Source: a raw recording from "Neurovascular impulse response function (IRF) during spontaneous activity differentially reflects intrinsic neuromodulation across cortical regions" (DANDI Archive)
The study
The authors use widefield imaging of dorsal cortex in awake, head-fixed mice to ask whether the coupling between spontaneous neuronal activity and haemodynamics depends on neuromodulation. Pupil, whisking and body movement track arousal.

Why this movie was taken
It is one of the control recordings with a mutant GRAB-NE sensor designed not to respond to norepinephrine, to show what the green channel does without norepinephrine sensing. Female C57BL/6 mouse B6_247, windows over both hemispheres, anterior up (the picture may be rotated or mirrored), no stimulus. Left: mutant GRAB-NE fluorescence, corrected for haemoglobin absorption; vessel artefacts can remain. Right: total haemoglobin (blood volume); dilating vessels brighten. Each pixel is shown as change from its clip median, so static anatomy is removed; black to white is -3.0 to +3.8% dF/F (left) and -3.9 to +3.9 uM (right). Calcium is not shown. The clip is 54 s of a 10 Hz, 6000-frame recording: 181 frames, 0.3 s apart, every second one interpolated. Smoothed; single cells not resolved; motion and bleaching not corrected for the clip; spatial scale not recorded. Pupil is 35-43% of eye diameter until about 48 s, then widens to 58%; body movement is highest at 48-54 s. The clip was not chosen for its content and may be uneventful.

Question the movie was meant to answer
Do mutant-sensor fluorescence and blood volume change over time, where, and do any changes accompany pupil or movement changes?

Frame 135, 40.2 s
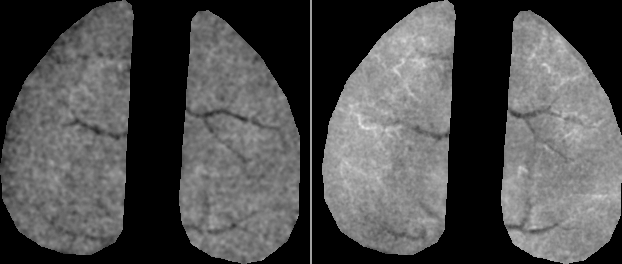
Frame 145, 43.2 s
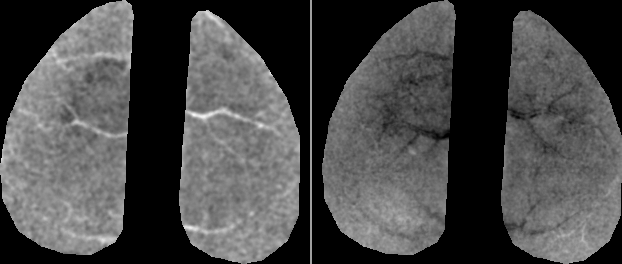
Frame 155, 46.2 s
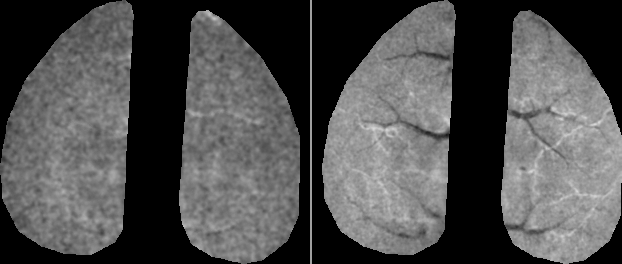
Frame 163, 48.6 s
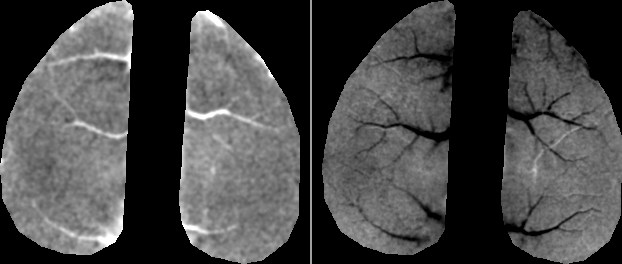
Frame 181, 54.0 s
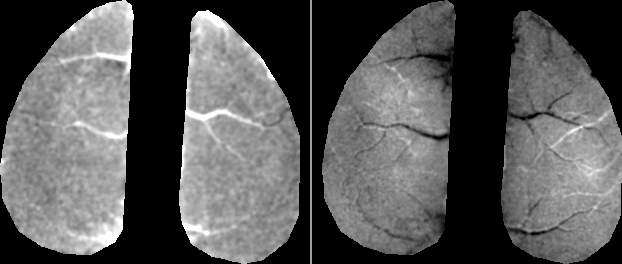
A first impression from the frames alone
A norepinephrine-blind sensor brightens across the whole cortex as pupil and movement rise. Seen: from 49.2 s tissue fluorescence is raised in every region and stays raised to 54.0 s (about 1-1.6% in the notes), while blood volume rises, falls at 52.2 s and rises again beneath it. Local volume therefore does not set its level. Inference: a slower arousal-linked variable, such as tissue oxygenation error, pH or chloride effects on the fluorophore, flavoprotein autofluorescence or axial movement, could set it. A working sensor could show the same component and have it read as release. It is one episode, so coupling is not established by this clip alone.

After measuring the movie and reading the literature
Norepinephrine-blind sensor still brightens with arousal
In two mice, a control sensor built not to detect norepinephrine still glowed brighter across the cortex in all six pupil-widening episodes found, by about 0.4 to 1.4% on average, for a reason that these data cannot identify.

The tests that would name the cause could not be run: no separate oxy- and deoxyhaemoglobin, no raw registered frames, no axial position, no GFP-only mice. What follows establishes an association, not a mechanism.

Widening pupils mark rising arousal, when a working GRAB-NE sensor should brighten. The mutant should not, yet in this clip tissue averages 0.93% at 49.2-54 s against -0.16% (sd 0.38) at 30-44 s, in all six cortical regions sampled. The reader's 1-1.6% is slightly high, and one frame dips to 0.28%.

The reader noted that one episode cannot establish coupling. Defining events from pupil alone, 6 of 6 episodes in 3 clips and two mice exceed every low-pupil bin of their own clip. The fourth clip has no pupil event, r 0.18, and brightens by 1.35% at its end with almost no dilation: pupil is not the only correlate. Pooled four-clip mean r is 0.69, circular-shift p about 5e-5, but mispaired pupil traces can reach 0.60, and the mice number two.

Total blood volume does not set the level by itself: a lagged model predicts 0.06 of 1.03%. Haemoglobin is not thereby excluded. Slopes are larger on large vessels and their tissue map resembles that of blood volume (r 0.37-0.84). After lagged blood volume, an in-plane displacement proxy and vessel haemoglobin, frame-level correlation falls from 0.61, 0.66 and 0.71 to 0.39, 0.42 and 0.53. Part is therefore shared with those variables. Movement bursts at low pupil, nine in all, coincide with lower fluorescence in four and higher in five, so movement alone is an incomplete account but is not cleanly separated. The displacement proxy is weak and axial motion is unseen.

I favour imperfect haemoglobin correction (about 55%), then movement (20%); metabolism-linked autofluorescence and pH, chloride or residual binding remain possible. Median subtraction, smoothing, interpolation and clipping could not create the rise, but the authors' own correction could.

The dataset record gives no mutant result and the paper was not found; it may plot this control. The nearest work that I opened, PMC12119086, finds GFP rising about 1% at locomotion and widefield GRAB-NE1m resembling GFP, attributed to haemodynamic occlusion. What is left as new is narrow: an NE-insensitive GRAB, after haemoglobin correction, rising with pupil in two mice. It is a new case of a known kind, and a caution for small GRAB-NE signals, since mutant slopes overlap the two working-sensor clips across different animals.

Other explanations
1. Brain movement, including axial or focus change, about 20%. For: a vessel-gradient in-plane proxy correlates with pupil (0.65/0.58 main, 0.67/0.55 other5) and shifts 1.8 sd in the main event; 6 of 6 pupil events lie in or next to raised movement in places, and other2's final rise coincides with body 3.2. Against: body bursts of at least 3.3 mV in low-pupil bins, 9 in all, gave clearly negative fluorescence in 4 (-0.24 to -0.38) but positive in 5 (0.19 to 0.67), two of them in other3 leading into its pupil event, so movement alone is not sufficient, though not dissociated cleanly. The proxy is weak: in visibly embossed frame 125 only its y term responds (z 2.8; x 0.0), and asymmetric vessel dilation can mimic it. Axial motion not measurable. 2. Flavoprotein or other activity-linked autofluorescence, about 10%: untested; sensor-free widefield responses were greatly attenuated or absent in PMC12119086. 3. pH, chloride or residual ligand binding, about 10%: untested; pH argued too small and of wrong sign for GFP in PMC12119086. 4. Drift or coincidence, about 5%: detrended r 0.78, 0.86, 0.86 and 0.50; but mismatched clips reach r 0.60. 5. Total blood volume alone: not sufficient by the lagged HbT model.

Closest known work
Nearest, PMC12119086 (opened): GFP rises about 1% at locomotion onset in two-photon V1 layer 2/3, widefield GFP responds across dorsal cortex, and widefield GRAB-NE1m responses resemble GFP; attributed to haemodynamic occlusion. Left as new here: an NE-insensitive GRAB, after haemoglobin correction, followed against pupil. PMC10853926 (opened): GFP mimics GRAB-5HT after whisker stimulation, as a fast decrease. PMC13251989 (opened): fibre photometry; twitch- and whisk-aligned signals absent in GFP controls, which is contrary, though longer-latency non-specific sensory changes occurred. PMC11177117 (opened): correction method; no mutant control in passages read. PMC10519836 (opened): no relevant passage. PMC11209646 (abstract only): voltage and haemodynamics follow arousal. PMC6533151 and PMC11364517 (GRAB-NE sensor papers) could not be opened.

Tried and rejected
Lagged total HbT as sole cause (0.06 of 1.03%). Linear drift. Saturation, 0.05-0.1%. Measurements against my reading: other2 r 0.18, 2 s partials -0.05 to -0.13 and unexplained 1.35% final rise; mismatched pupil traces up to r 0.60; shifted maximum in other3 0.82 against 0.87; without event bins r only 0.46, 0.64, 0.60, -0.16; 2 s partials given the in-plane proxy were 0.67, 0.67, 0.81 and -0.07, but joint frame-level ones are 0.39-0.53 and -0.01; other2 has 96.4%, not all, tissue pixels positive. Body given pupil is near zero in B6_247 (-0.09, 0.05) but 0.48-0.50 in B6_251. Working-sensor slopes 0.177 and 0.020 %/pupil point span mutant slopes of 0.059-0.192, but other animals and pupil ranges make subtraction meaningless.

